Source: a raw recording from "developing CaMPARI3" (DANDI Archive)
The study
CaMPARI is a fluorescent calcium sensor that violet light converts permanently from green to red while calcium is high. It also dims reversibly on binding calcium, opposite in sign to GCaMP. The authors expressed CaMPARI1 and candidate variants in mice with viral vectors and compared them by two-photon imaging of living visual cortex.

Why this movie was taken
It is one of many recordings for that comparison. Mouse phpV12-4 (P60) received CaMPARI1 variant 12 by retro-orbital PHP.N virus. Imaging was at 950 nm, about 140 um deep, during visual stimulation of unstored type and timing. Left: fluorescence. Right: same area, fall below each pixel's 85th percentile in the clip, in noise units (1 black, 10 white), so dimming appears white. The clip runs 0 to 59.6 s in 150 frames, each averaging 12 raw frames (about 0.4 s), smoothed in time and space. It is a 172x172 px crop of a 512x512 field, enlarged 2-fold, placed using the authors' traces, not at random. No scale is recorded. Motion and bleaching are uncorrected; noise, movement, stray light or vessel shadows can also show. No structures are labelled.

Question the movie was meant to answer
Does this variant's fluorescence change in the cortex during visual stimulation, and if so where and when?

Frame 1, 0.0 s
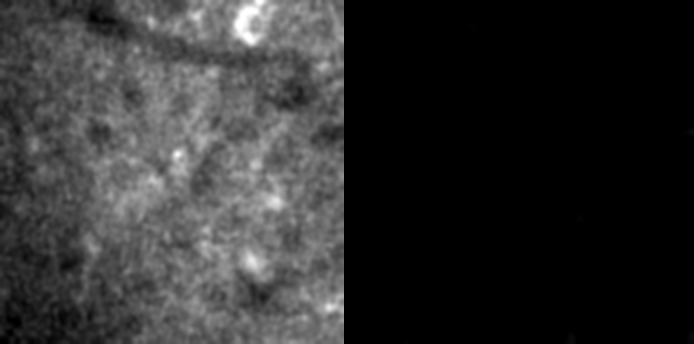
This is upper visual cortex in a living mouse, about 140 µm down and so probably superficial layer 2/3, where neuronal cell bodies sit within a dense neuropil of dendrites, axons and synapses. One strongly expressing cell, probably a neuron, shows CaMPARI in a cytoplasmic ring around a darker centre, as expected if the sensor is kept out of the nucleus. The diffuse, grainy signal elsewhere is probably mostly labelled neuropil, its bright spots perhaps processes cut in cross-section. The dark band beside the ringed cell is probably a blood vessel, and the rounder dark patches could be weakly labelled cell bodies or other vessels.

When visual input makes neurons fire, calcium enters through voltage-gated channels and synaptic receptors, and pumps and exchangers then clear it. Calcium binding should dim this sensor and clearance restore it; the recording tests whether variant 12 reports such changes, and whether they occur in single cells or across shared neuropil.

At present almost no dimming registers in the ringed cell or the neuropil, so the sensor is near the upper end of its brightness for this clip. That fits low resting calcium, but uncorrected bleaching would also make early frames bright, and the stimulus state is unknown.

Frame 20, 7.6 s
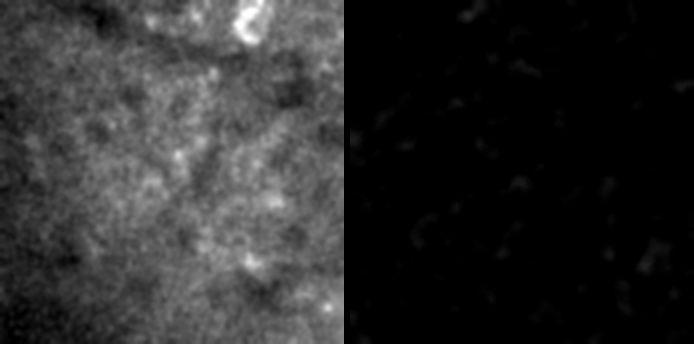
The tissue shows no convincing calcium response yet, but its fluorescence falls steadily, by about 3% from 0.0 to 7.6 s. The ringed cell, the neuropil and the dark vessel all lose a similar fraction, so the fall is not confined to sensor-rich structures. Bleaching or a slow change in collected light fits this better than calcium, which should act most on labelled neurons.

From about 5 s, faint specks of dimming appear across the neuropil and become more numerous by 7.6 s, but they barely exceed the noise floor and mostly change place from moment to moment. A burst of firing in one neuron should instead dim its whole cytoplasmic ring together, and strong shared input should dim a continuous stretch of neuropil. Calcium could be rising weakly in scattered dendrites and axons, but noise on top of the slow fall explains the specks at least as well.

The ringed cell falls no more than its surroundings, so its calcium has probably not risen much, though a brief or small transient could be missed. An oblique dark strip in the central neuropil persists throughout and is probably a small vessel, not a dimming cell.

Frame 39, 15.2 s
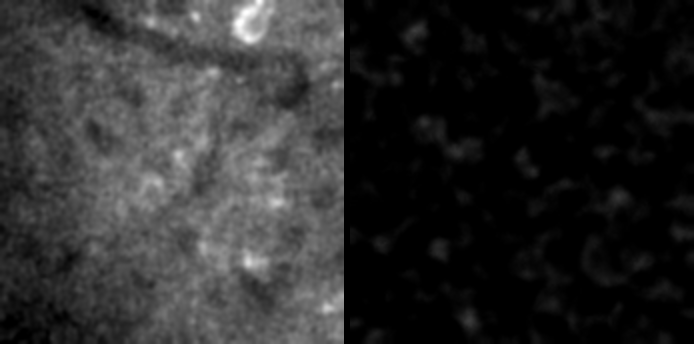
The neuropil dims weakly and reversibly over several seconds, the first change here that looks coordinated. Dimming is almost absent at 8.8 s, spreads across much of the tissue by 10.0 s, is most widespread near 11.2 s, then recedes to scattered patches by 14.0 s, with a slight return at 15.2 s. Because it recovers, bleaching alone cannot explain it, and the earlier specks were not the start of a steady rise.

Shared visual input or an arousal change could produce this, by raising calcium modestly in many axons and dendrites at once before pumps clear it. However, the dimming stays near the noise floor, and its patches shift position. The ringed cell does not stand out from its surroundings, so a strong burst there is unlikely. Tissue movement is a serious alternative: the ring looks more closed and the probable vessel more continuous at 15.2 s than at 7.6 s, suggesting a slightly different depth. Without stimulus timing, a visual response remains unproven.

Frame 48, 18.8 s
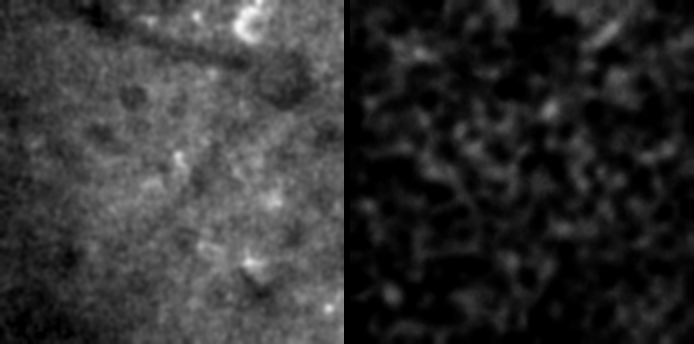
The neuropil enters a second, stronger episode of dimming, but the tissue is also moving through the imaging plane, so this is not clean evidence of rising calcium. Dimming stays sparse until 16.8 s, spreads across the neuropil by 17.6 s and is stronger at 18.4 and 18.8 s, with no recovery yet.

Shared synaptic input could raise calcium in many axons and dendrites this quickly. Over the same seconds, though, a round dark profile, perhaps an unlabelled cell body or a vessel in cross-section, appears below the long vessel, and the dark patch at that vessel's end enlarges. The oblique strip I said persists throughout nearly fades, as a small vessel leaving focus would. The ringed cell dims along one edge and opens into a crescent, whereas a burst should dim its whole cytoplasm.

A depth shift therefore probably explains the local changes and perhaps much of the diffuse dimming. Arousal or running could cause both movement and activity, but neither was recorded here.

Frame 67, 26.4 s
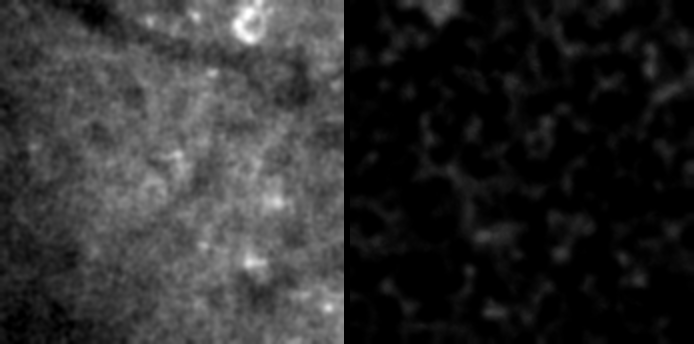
The neuropil recovers from its second dimming and then dims again to the same depth, with signs that the tissue has changed depth. Dimming is greatest near 19.2 s, recedes from 20.0 s and is sparse by 21.6 s, so the second episode was also reversible. It then rises within about 2 s to an equal peak near 23.2 s and subsides by 26.4 s. Each swing changes the mean fluorescence by less than 2%.

At 24.0 s the round dark profile below the long vessel sharpens again, the patch at that vessel's end enlarges and the ringed cell is an open crescent, much as at 18.8 s. By 26.4 s that profile has blurred and the ring has closed. Movement therefore remains a serious explanation, but the profile is sharpest only after the dimming has begun to recede, so the pairing is loose. Shared activity, or vessels above the imaged layer blocking more light, could also contribute.

One patch, on the long vessel's edge, stays dim from 24.0 to 26.4 s. The vessel probably shifted or widened there, shadowing or displacing labelled neuropil. No cell body shows a convincing calcium transient.

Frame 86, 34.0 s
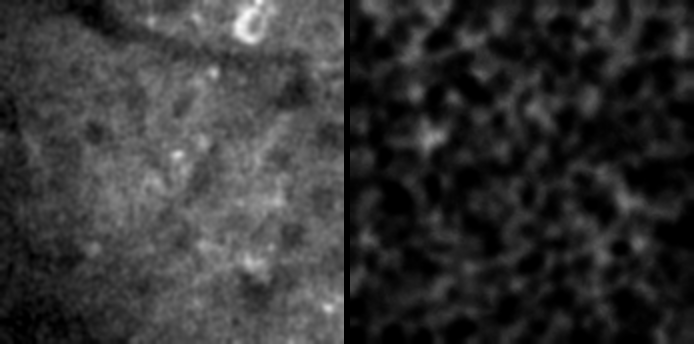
The neuropil rests for several seconds, then enters a third widespread dimming. Through 31.6 s it regains the level of earlier rest periods, though it stays about 5% below its starting brightness. Fluorescence falls from about 32 s, and by 34.0 s moderate dimming occupies roughly two-fifths of the tissue and is still growing. A modest calcium rise shared by many axons and dendrites could do this, driven by visual input or arousal; movement or blood-flow changes could too.

During the rest a compact patch beside a round dark profile dims by about 9% relative to its surroundings, strongest near 29.2 s, and recovers by 31.2 s. A weakly labelled cell or dendrite gaining calcium is possible, but the patch forms a partial border rather than a ring, so a shifting edge is at least as likely. Weaker dimming borders the same profile at 34.0 s.

The tissue is also shifting: an oval dark profile sharpens in the central neuropil by 34.0 s and a bright spot, probably a process, fades. The ringed cell has begun to dim slightly more than its surroundings, about 4% against 3%, which is too little to call a transient.

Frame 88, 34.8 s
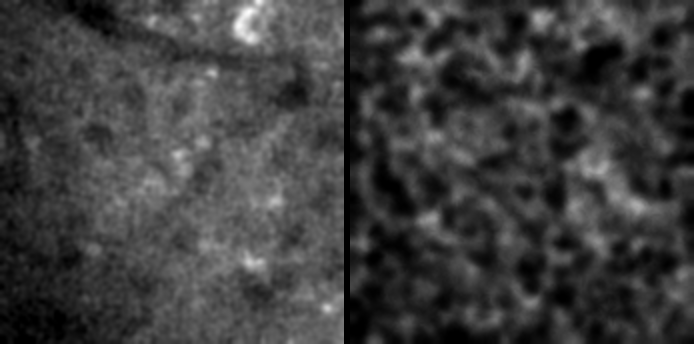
The neuropil dims further in this third episode, and within it one compact, soma-sized site begins to dim more than its surroundings. An oblique band in the neuropil beyond the central dark strip begins as a small spot at 34.0 s and lengthens by 34.4 s. By 34.8 s its end nearer the strip has become a faint ring, about 3.5% dimmer than the adjacent neuropil. That shape suggests a single neuron starting to load its cytoplasm with calcium, although at this strength noise or a shifting edge is not excluded. The rest of the band could be its dendrites or neighbouring processes sharing the same input.

The whole tissue loses about 2% of its fluorescence in this second, roughly doubling its deficit from the preceding rest to 4%. Shared visual or arousal-related input could raise calcium that broadly.

The tissue shifts in the same second, however: the ringed cell opens from a closed ring to a crescent, the oval dark profile fades and the patch at the long vessel's end darkens. Dimming beside the round dark profile subsides as that edge blurs, which supports edge movement there. Movement and calcium remain unseparated for the diffuse signal.

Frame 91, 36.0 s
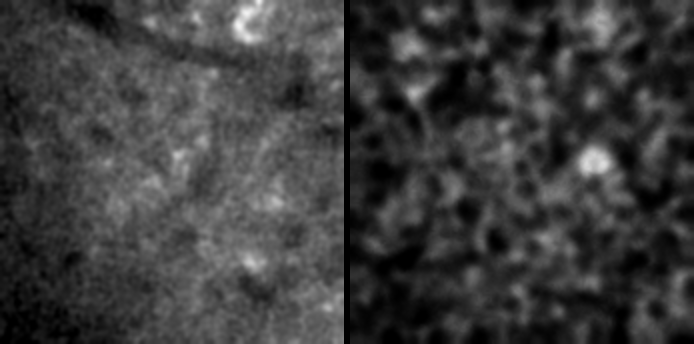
A single neuron now probably fires: this is the movie's first convincing cell-body calcium response. Its compact ring of dimming, faint at 34.8 s, is clear at 35.2 s and strongest around 35.6 s, when the cell is about 7% dimmer than the neuropil around it. It is close in size to the bright ringed cell. The weaker centre at 35.2 to 35.6 s fits cytoplasmic CaMPARI binding calcium around a nucleus that holds little sensor. By 36.0 s the ring has filled into a disc, perhaps because the rim is already recovering or because cytoplasm above or below the nucleus contributes. Action potentials opening voltage-gated calcium channels would load the whole cytoplasm this way. At rest this cell is only a faint ring, hard to tell from the neuropil.

The oblique band that led to this soma weakens as the ring strengthens; whether it included the cell's dendrites is unclear. The neuropil as a whole is at its dimmest near 35.2 s.

The vessel edges still shift slightly, but a sharply confined ring is hard to explain by movement alone. The ringed cell also dims, by about 7% against 5% in its surroundings, but its crescent shape leaves movement possible there. Visual drive remains unproven.

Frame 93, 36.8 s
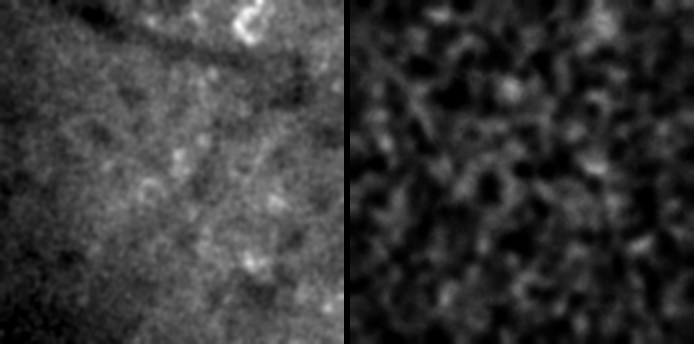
The responding neuron now clears its calcium, and its sensor regains much of its brightness. Dimming of its soma weakens at 36.4 s and shrinks to a faint patch over its centre and one side by 36.8 s, when it is still almost 3% dimmer than its surroundings. The dip is wider than half its depth for nearly 2 s. Pumps and exchangers probably remove the calcium after a brief burst of spikes; the visible decay also includes calcium release from CaMPARI and the clip's smoothing. The rim recovers before the centre, which could be slower recovery in or around the nucleus, noise or a slight shift.

At 36.8 s a faint fluorescent ring stands out where this soma dimmed, which fits a recovering cytoplasmic rim around a still-dim centre.

The neuropil regains only about a third of its loss since 35.2 s and remains about 3% below its earlier resting level. The third episode has therefore eased rather than ended.

The bright ringed cell is still largely a crescent and dimmer than before, while another small ring sharpens, so the depth may be changing too. Earlier depth shifts produced no such compact soma signal, so calcium remains the better explanation for this cell.

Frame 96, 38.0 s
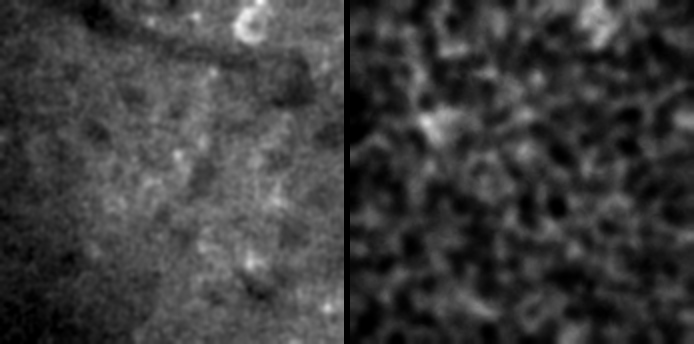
The responding neuron finishes recovering: its last patch of dimming fades after 37.2 s and is within noise by 38.0 s, so calcium there is back near rest and the burst left no lasting load. The neuropil around it does the opposite. Its fluorescence falls again from 37.2 s and by 38.0 s is almost 4% below the earlier resting level, close to the 35.2 s low. A shared calcium load could be returning, but movement or altered blood flow fits as well, because no second soma joins in.

A local signal also grows beside a dark patch in the neuropil below the long vessel, at the edge that dimmed near 29.2 s. It begins at 36.8 s as a thin oblique line, strengthens by 37.6 s and spreads into a wedge by 38.0 s, about 7% dimmer than its surroundings. A dendrite or part of a cell could be gaining calcium repeatedly there. The early line beside an undimmed strip fits a shifting edge better, and the patch at the vessel's end darkens over the same interval.

The bright ringed cell is now dimmer around its whole outline, by about 8% against 4% nearby. A slow calcium rise is possible, but its outline changes too, closing more fully by 38.0 s.

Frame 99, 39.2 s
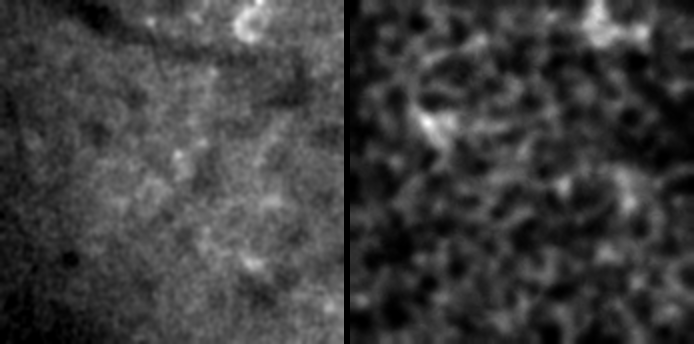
The neuropil stays widely dimmed, about 4% below its earlier resting level at 39.2 s and almost as deep as at 35.2 s. Shared calcium could sustain this, but no soma-shaped ring accompanies it and the responding neuron stays quiet, so bleaching, movement or blood-flow changes are strong alternatives.

The tissue also changes depth, which probably explains much of the local dimming. By 38.8 s a sharp round dark profile, probably a vessel in cross-section, stands out in the lower neuropil, and a hair-thin dark branch, perhaps a capillary, comes into view on the long vessel.

Two compact spots of dimming strengthen in the neuropil by 38.8 s and persist. One lies where a bright spot, probably a process, fades, and the other beside the central dark strip, as expected when structures leave focus or edges shift. The wedge beside the dark patch also persists without spreading, which looks more like displacement than a brief calcium transient.

The ringed cell reaches its lowest brightness, about 9% down all round its outline against 4 to 5% in its surroundings. This slow decline since about 32 s could be a sustained calcium load, but loss of focus could also dim the brightest cell most.

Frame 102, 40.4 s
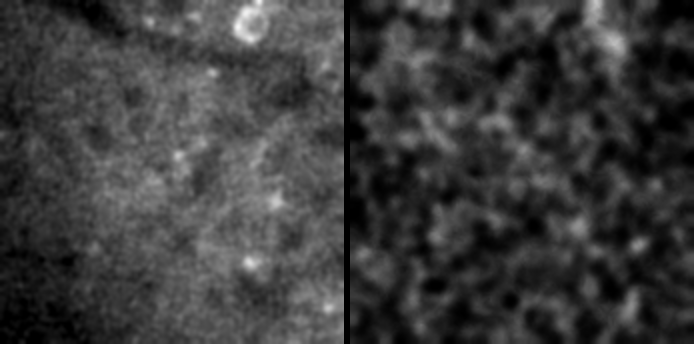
The tissue refocuses, and several local dim spots fade with it, while the broad dimming of the neuropil only begins to ease. The sharp profile in the lower neuropil softens after 39.2 s, by 40.0 s the capillary-like branch on the long vessel has faded and the bright cell looks more closed, and by 40.4 s the probable process beyond the central strip is a sharp bright spot again.

The two compact dim spots fade by 40.0 s, and the wedge beside the dark patch shrinks to a faint streak by 40.4 s. Calcium clearance could also restore brightness, but recovery at separate sites alongside refocusing fits displaced structures better.

The neuropil is still between 3 and 4% below its earlier resting level, so whatever dims it diffusely outlasts these local shifts. That weakens focus as the only cause, and leaves shared calcium, blood-flow change and bleaching open.

The ringed cell remains about 7% dimmer than at rest, against 4% nearby, even though the strongest dimming is now confined to its upper end and one lower flank. Its ring is more closed, so loss of that rim from focus does not fully explain the deficit. The earlier responding soma stays quiet.

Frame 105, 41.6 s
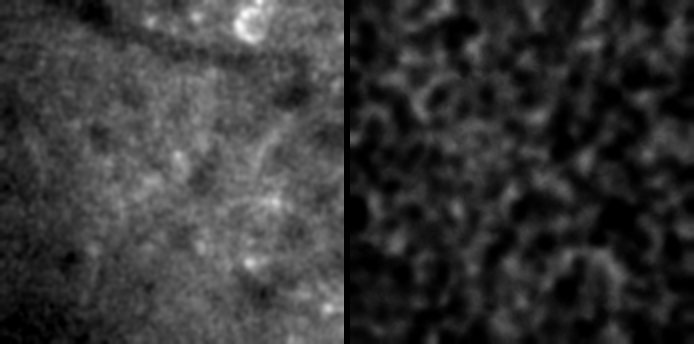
The neuropil recovers about a third of its loss between 39.2 and 41.6 s, but it remains nearly 3% below its earlier resting level. Part of the third episode was therefore reversible; the remainder could be a lasting calcium load, bleaching, a changed depth or altered blood flow.

The bright ringed cell recovers faster, from about 9% to 4% below rest, and its strongest local dimming is gone by 41.2 s. Calcium clearance could do this after a slow rise, but refocusing could too, and the ring opens partly by 41.6 s without renewed dimming.

The tissue again changes depth. A slender oblique process, probably a dendrite, sharpens from 40.8 s, and a fainter one appears on the opposite side by 41.2 s. Meanwhile, the bright spot just below the long vessel fades and the patch at the vessel's end darkens. Falling calcium could brighten a dendrite, but these simultaneous opposite changes fit refocusing better.

A weak arc of dimming forms around the dark patch next to the lower bright spot by 41.2 s and persists. It is incomplete and broader than the ringed cell, so a shifting edge is likelier than a soma firing.

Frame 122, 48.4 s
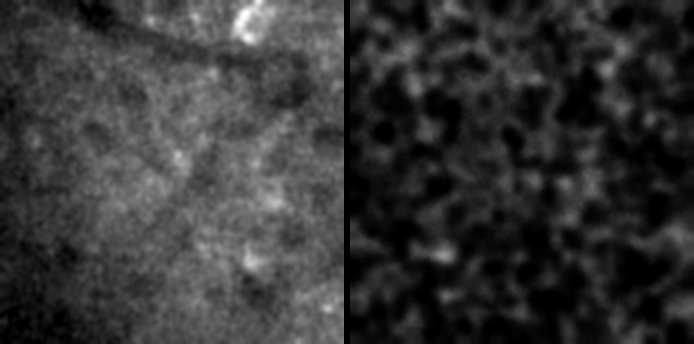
The neuropil holds a partly dimmed level for nearly seven seconds, about 2.5 to 3% below its rest before the third episode, with only small undulations. Dimming is slightly stronger at 42.8 s, eases by 44.8 to 45.6 s and rises a little near 47.6 s. A deficit this flat argues against repeated large bursts of shared activity; bleaching or a settled change in depth or blood volume probably accounts for much of it.

The responding neuron's ring does not reappear, so its burst remains a single event so far. If the stimulus continued through this interval, it did not drive that cell detectably.

The arc around the lower dark patch is gone by 42.8 s without becoming a soma-shaped ring, which favours a shifting edge. The tissue keeps changing depth: the probable dendrite blurs, and an oval dark profile sharpens at 44.8 s, then gives way to a longer oblique strip, perhaps a capillary, by 48.4 s.

One compact spot dims from 47.2 s and is strongest at 48.4 s, where the bright tip of the fainter process has faded. Calcium could dim it, but the process leaving focus is likelier. The bright ringed cell changes outline while staying close to its surroundings in brightness.

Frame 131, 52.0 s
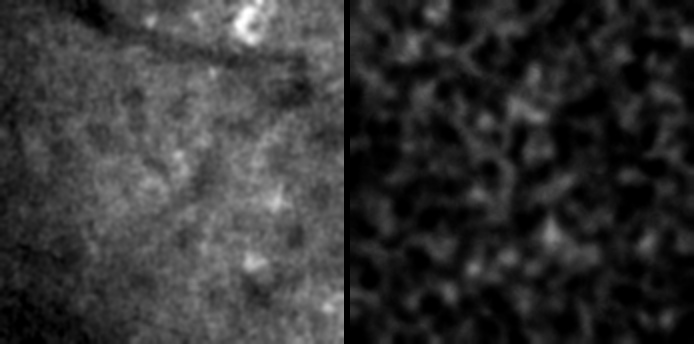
The neuropil brightens slightly but does not return to its earlier rest. Its deficit shrinks to about 2% by 49.6 s and stays there through 52.0 s, with small patches of dimming still scattered through it. This plateau gives no sign of a new shared calcium load, and a lasting loss from bleaching or a changed depth would look the same. The responding neuron's compact ring does not return, so its burst is still the only convincing cell-body response.

The dim spot at the fainter process weakens from 48.8 s and has merged with its surroundings by 50.0 s. Calcium clearance or refocusing could explain that. A short streak then appears beside the central dark strip at 50.4 s and breaks up after 50.8 s. Calcium in a dendrite is possible, but the strip changes from a long line to a compact dark patch over the same period, so a shifting vessel edge is likelier.

The bright ringed cell stays an open crescent until 51.2 s and is nearly closed by 52.0 s, without whole-cell dimming. That fits another depth change rather than firing.

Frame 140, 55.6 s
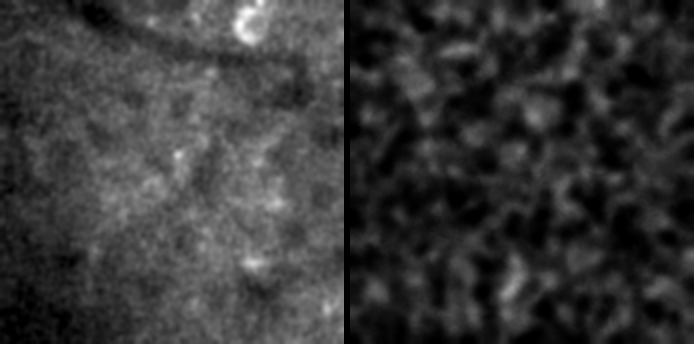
The neuropil holds its plateau, then dims slightly across many sites. Its deficit stays near 2% through 53.6 s and grows to about 3% by 55.6 s. A modest calcium rise in axons and dendrites could begin this way, but the change is under 1% and well short of the rapid fall at the start of the third episode.

The tissue also shifts over the same seconds: the central dark strip becomes shorter and broader by 54.4 s, the probable process beyond it fades, and the lower bright spot flattens by 55.2 s. Depth change is therefore at least as good an explanation. A short streak in the lower neuropil and a weak open arc beyond the strip appear by 55.2 s, but neither forms the compact closed ring of the responding soma. The responding soma itself dips by only about 2% near 54.0 s, a third of its earlier response and without a ring, so no second burst is evident.

The bright ringed cell goes from open to nearly closed, dimming faintly only at its upper end and barely more than its surroundings, which argues against firing throughout its cytoplasm.

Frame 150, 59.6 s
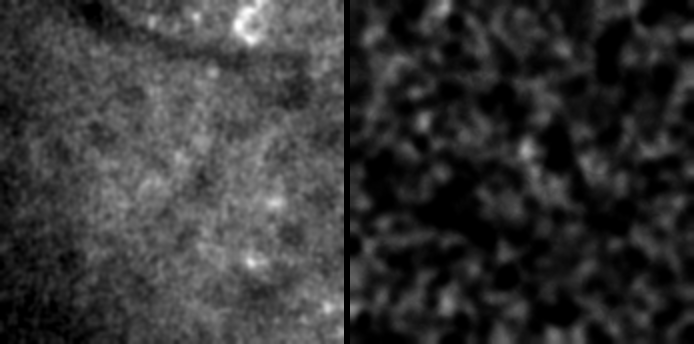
The neuropil ends the clip still dimmed: it brightens only slightly, from about 3% below its earlier rest at 56.4 s to a little over 2% at 59.6 s. Weak dimming stays scattered through 58.8 s and is sparser by 59.6 s. Overall the tissue finishes about 7% darker than it began, so bleaching, or another slow loss, may well underlie part of the late signal, even though it cannot explain the earlier dips that recovered.

The lower streak breaks up by 56.4 s. A roughly cell-sized arc appears beyond the central strip at 58.4 and 58.8 s, but it stays open and is gone by 59.6 s, so a second neuron firing is possible but unconvincing. One compact spot dims at 59.6 s where a bright spot, probably a process, fades beside the strip. That process probably left focus, because a thin process near the lower bright spot also fades and the bright cell closes from a crescent without dimming.

Variant 12 thus probably reported one brief somatic transient, near 35.6 s. The ringed cell's slower dimming, the diffuse episodes and their link to vision remain unresolved.

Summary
CaMPARI variant 12 fills neuronal cytoplasm and dims reversibly when calcium binds. Firing opens calcium channels; pumps and exchangers then restore low calcium and brightness. In this superficial visual cortex the neuropil lost about 7% of its fluorescence over the minute. On that slow decline it dimmed by 1 to 2% and recovered near 11, 19 and 23 s. A larger fall of 4% came between about 32 and 35.2 s; it eased briefly at 36.8 s, deepened again until about 40 s, and recovered only partly. Shared input to many axons and dendrites, tissue movement, bleaching and light absorption by changing blood vessels could all contribute.

One neuron probably fired. A compact ring of dimming emerged from 34.4 s, was strongest near 35.6 s at about 7% below its surroundings, and was gone by about 38 s. No comparable dip occurred there at any other time. The bright ringed cell dimmed more slowly around its whole outline, reaching about 9% at 39.2 s against 4 to 5% nearby, and recovered over several seconds; calcium or focus could explain it.

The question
The movie answers this partly. Variant 12's fluorescence does change, and one soma-shaped, reversible dimming in the neuropil beyond the central dark strip is probably a calcium response. The frames from 34.4 to 37.2 s show it, and at 36.8 s a faint fluorescent ring lies where the soma had dimmed. It is a single event in one cell, and a patch beside a dark profile dimmed about as much near 29 and 39 s without forming a ring. Confidence is therefore moderate and rests on the ring shape as well as the size.

The diffuse episodes cannot be assigned to calcium. Sideways movement was very small, but changes in depth were not measured directly. Other clips of this variant show similar slow losses and shared dips. In mouse visual cortex, full-field gratings also lower the fluorescence of calcium-insensitive GFP, attributed to absorption by blood (PMC12119086). CaMPARI1 itself dims in some visual-cortex neurons during gratings (PMC9871923), but stimulus timing is missing here, so no change can be called visually driven. The crop was also chosen from the traces, so it cannot show how common responses are.

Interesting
1. The soma responded as the neuropil reached its lowest point, and an oblique band of dimming touched its position from 34.0 s. Local or dendritic input may have preceded its spikes. Confidence is low, with one event and movement. Faster volumetric imaging of sparsely labelled neurons, with a calcium-insensitive reference protein, would test the order.

2. The responder was barely visible at rest and dimmed for about 2 s, whereas the brightest cell dimmed and recovered over more than 10 s. Heavy sensor expression might buffer calcium and slow its clearance, or the bright cell may simply have drifted in focus. Confidence is very low, with two cells. Comparing brightness with response size and duration across many cells, with patch recording in some, would test this.

3. Neuropil dimming recurred irregularly, and changes of focus did not follow it closely. Arousal, vessel dilation or movement could each contribute, and the animal's state is unknown; a published CaMPARI protocol used light anaesthesia (PMC9871923). Confidence in any cause is low. Recording running, pupil and vessel diameter alongside stimulus times, with a reference protein, would separate these.

